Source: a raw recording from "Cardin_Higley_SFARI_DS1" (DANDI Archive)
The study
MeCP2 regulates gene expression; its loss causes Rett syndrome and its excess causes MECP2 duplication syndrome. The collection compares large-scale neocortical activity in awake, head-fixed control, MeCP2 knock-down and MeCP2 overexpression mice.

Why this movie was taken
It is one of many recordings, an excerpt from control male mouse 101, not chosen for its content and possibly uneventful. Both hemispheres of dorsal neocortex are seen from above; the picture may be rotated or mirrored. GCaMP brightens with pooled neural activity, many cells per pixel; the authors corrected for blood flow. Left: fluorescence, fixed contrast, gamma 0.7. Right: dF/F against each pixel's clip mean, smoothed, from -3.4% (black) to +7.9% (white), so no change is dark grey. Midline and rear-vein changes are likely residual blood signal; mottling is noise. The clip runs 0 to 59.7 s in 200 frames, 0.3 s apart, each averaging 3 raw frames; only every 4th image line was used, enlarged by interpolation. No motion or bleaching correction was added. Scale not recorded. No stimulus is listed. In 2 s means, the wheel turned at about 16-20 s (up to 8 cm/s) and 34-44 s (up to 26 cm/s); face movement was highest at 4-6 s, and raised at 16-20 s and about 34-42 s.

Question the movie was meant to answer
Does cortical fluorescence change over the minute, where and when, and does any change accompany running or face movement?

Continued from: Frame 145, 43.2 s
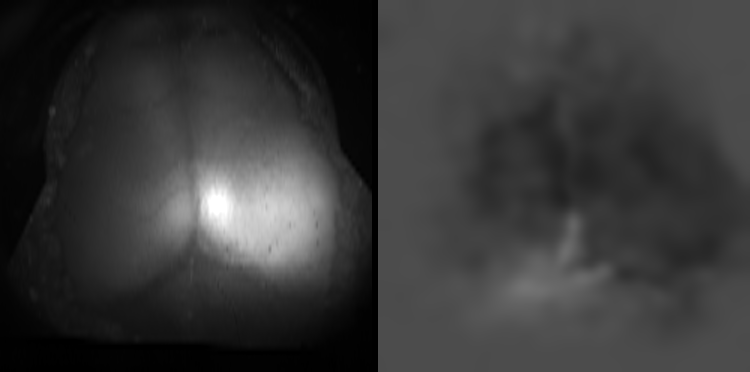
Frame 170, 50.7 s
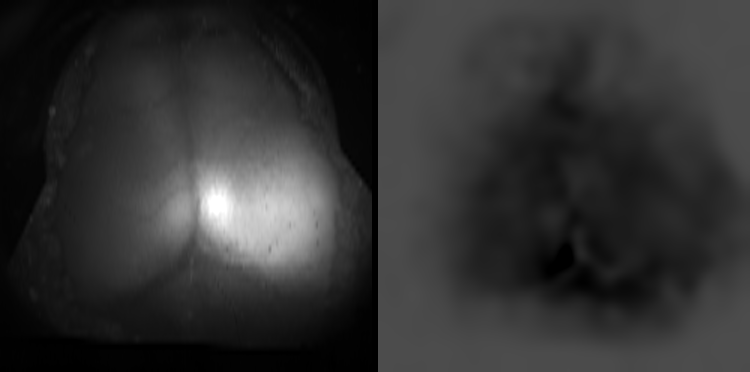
Both hemispheres settle into their longest and deepest low state so far once running ends, and the face is quieter than during the run. Cortex recovers only briefly at 43.8-44.4 s, when the weakly expressing hemisphere regains its mean as the rear veins brighten, while the brightly expressing one stays about 0.5-0.8% below. By 45.6 s both are about 2% below. They partly recover to 1% below at 46.5 s, reach their lowest, about 2.5% below, at 47.7-48.0 s, dip almost as far at 49.2-49.5 s, and remain 1.5-2% below now.

Loss of neuromodulatory and thalamic drive as arousal falls probably contributes: face movement, a sign of arousal, has dropped from about 39 during the run to 10-14, as low as at the very start, when cortex was also down. However, cortex stayed near its mean for several seconds after the first bout, when the face was still moving more. Delayed blood-volume change after the more vigorous run could also deepen this low. Because the one-minute mean includes the run itself, part of the deficit only reflects a raised reference.

Adjacent bright and dark patches at the venous confluence shift independently of cortex, so they more likely reflect vessel or brain movement than retrosplenial activity.

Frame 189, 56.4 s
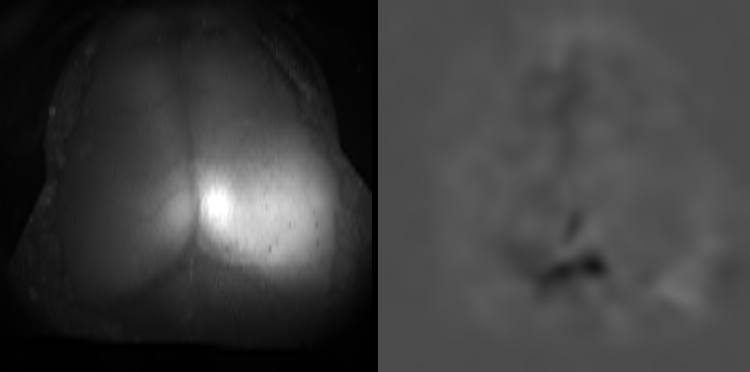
Both hemispheres climb out of the post-running low without running but as face movement returns, so this cortex recovers with renewed movement or arousal rather than clearly on its own. Cortex stays roughly 1.5-2% below its mean through 54.3 s. Reported face movement then triples, from its lowest of the minute at 52-54 s to 26-28 during 54-58 s.

The first change is local. At 54.6-54.9 s a medial posterior patch in the brightly expressing hemisphere jumps about 2% to its mean, with a weaker partner across the midline, and the lateral focus seen at 12.0 and 16.8 s stands out again, about 0.9% above its surroundings, while the rest stays low. The patch fades at 55.2 s, but the focus lasts to about 55.8 s. Sensory input to posterior and lateral areas is a plausible guess. The wider recovery follows: both hemispheres rise to about 0.6% below the mean at 55.5 s and slightly above it at 56.1 s, where they remain now. Returning neuromodulatory or thalamic drive fits, with recovery of blood volume also possible.

The rear veins are at the display floor during the local event and clear only from 55.5 s, so vascular clearing did not start it, but may have shared in the wider rise.

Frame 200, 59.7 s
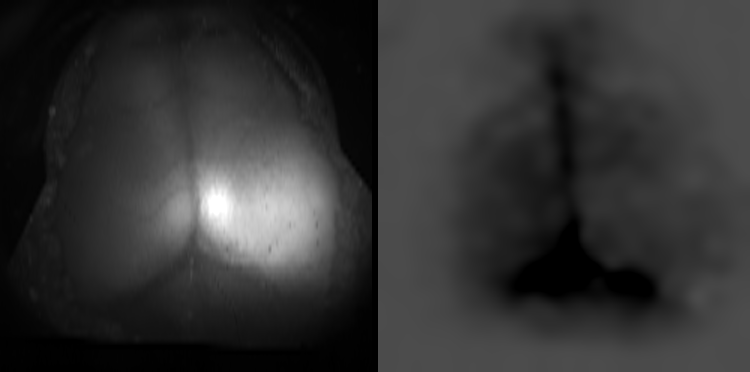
Both hemispheres lose their recovered level and dim again with no running reported, so the return to the mean at 56.4 s was brief rather than a settled state. The brightly expressing hemisphere is still slightly above its mean at 57.0 s, while the weakly expressing one is already sagging. Now the weak hemisphere is about 1.4% below its mean and the bright one about 1.1% below. Since 56.4 s they have lost similar amounts, about 1.5%. Reported face movement halves in these last 2 s, so fading thalamic or neuromodulatory drive is a plausible cause.

The rear veins darken early: both branches are dark by 57.0 s, the confluence is at the display floor from 57.9 s, and the sinus darkens along its length by the end. As in the earlier resting dips, residual blood absorption, perhaps from venous filling, may therefore contribute. Over the resting periods, however, veins and cortex mostly change in the same 0.3 s step, so a vascular lead is not a general rule.

Over the minute, the strongest cortex-wide rises accompany the two running bouts, but resting swings of about 2% show that running is not required for change.

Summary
The dorsal neocortex of this awake control mouse shifts largely as one sheet. GCaMP reports pooled calcium in many neurons, and shared neuromodulatory, thalamic and callosal input probably keeps the hemispheres in step. At rest, both hemispheres dipped and recovered by about 1-2.5% (near 2, 3.8, 12.3, 15, 25, 28 and 31 s), by similar amounts on the two sides. In the first running bout, cortex rose from below its mean at 16.5 s to about 3% above it by 17.7 s, and was nearly back by 18.9 s as the wheel slowed. In the second, it climbed from 33.3 s to about 3.5-4% at 34.5 s, was briefly interrupted at 36.0 s, and stayed raised until 42.0 s, increasingly unequally between hemispheres. It collapsed at 42.3 s, as the run ended, and a low of about 2% followed from 45 to 54.3 s. A brief local activation at 54.6-54.9 s preceded a return to the mean by 56.1 s, and cortex had dimmed again by 59.7 s. The sinus and rear veins often changed in the same steps, so residual blood signal or brain movement makes the neural amplitudes uncertain.

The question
The movie answers this partly. Cortical fluorescence clearly changes, mostly across both hemispheres together, and its largest rises accompany both running bouts (17.1-18.6 s and 33.9-42.0 s), each fading about when wheel speed dropped. Running is not required for smaller changes: cortex rebounded at 26.4 and 29.1 s with the wheel still, and dipped at 30.3 and 59.7 s. Face movement also goes with cortex. Across the 2 s bins the two rise and fall together (rank correlation 0.73), and a weaker relation remains with the wheel still (0.58): the low after running came with a quiet face, and the recovery with face movement at 54-58 s. The strongest episode, at 4-6 s, met only a rise toward the mean, and the resting relation was weaker in another recording of this mouse and in one control that never ran. Two bouts and 2 s behavioural averages cannot establish order or cause. The veins and midline at 30.3 and 42.0 s show why the size of the neural response remains unsettled.

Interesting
1. The hemispheres diverged during the second run: by 42.0 s the weakly expressing one was near 4.4%, the other 2.7%. The surplus was largest beside the sinus and rear veins, not where GCaMP was dimmest. Another recording of this mouse diverged the same way while running, but two controls with more even expression did not, so residual blood signal or slight displacement in this preparation is likelier than true lateralised activity. I am moderately confident. Imaging calcium-insensitive GFP, with the reflectance signal and motion tracking, would test this.

2. Cortex stayed low for about 9 s after the longer run, but not after the first. Face movement was then at its lowest, so this could be reduced arousal drive, or delayed blood-volume change. My confidence is low, from one event. Averaging many bouts by length and speed, with pupil size and electrode recordings, would help separate these.

3. A small lateral focus in the brightly expressing hemisphere appeared in the same place at rest at 12.0 s, in the first run from 16.8 s, in the second run at 34.8-36.9 s, and at rest again at 54.6-55.8 s. The last time, a medial posterior patch lit briefly, with a weaker partner across the midline. Such repeated local events are the best sign here of activity that is not global. They could be somatosensory, auditory or visual input. I am moderately confident that the focus is real and have low confidence in its area. Sensory mapping, atlas registration and whisker video with sound could test it.

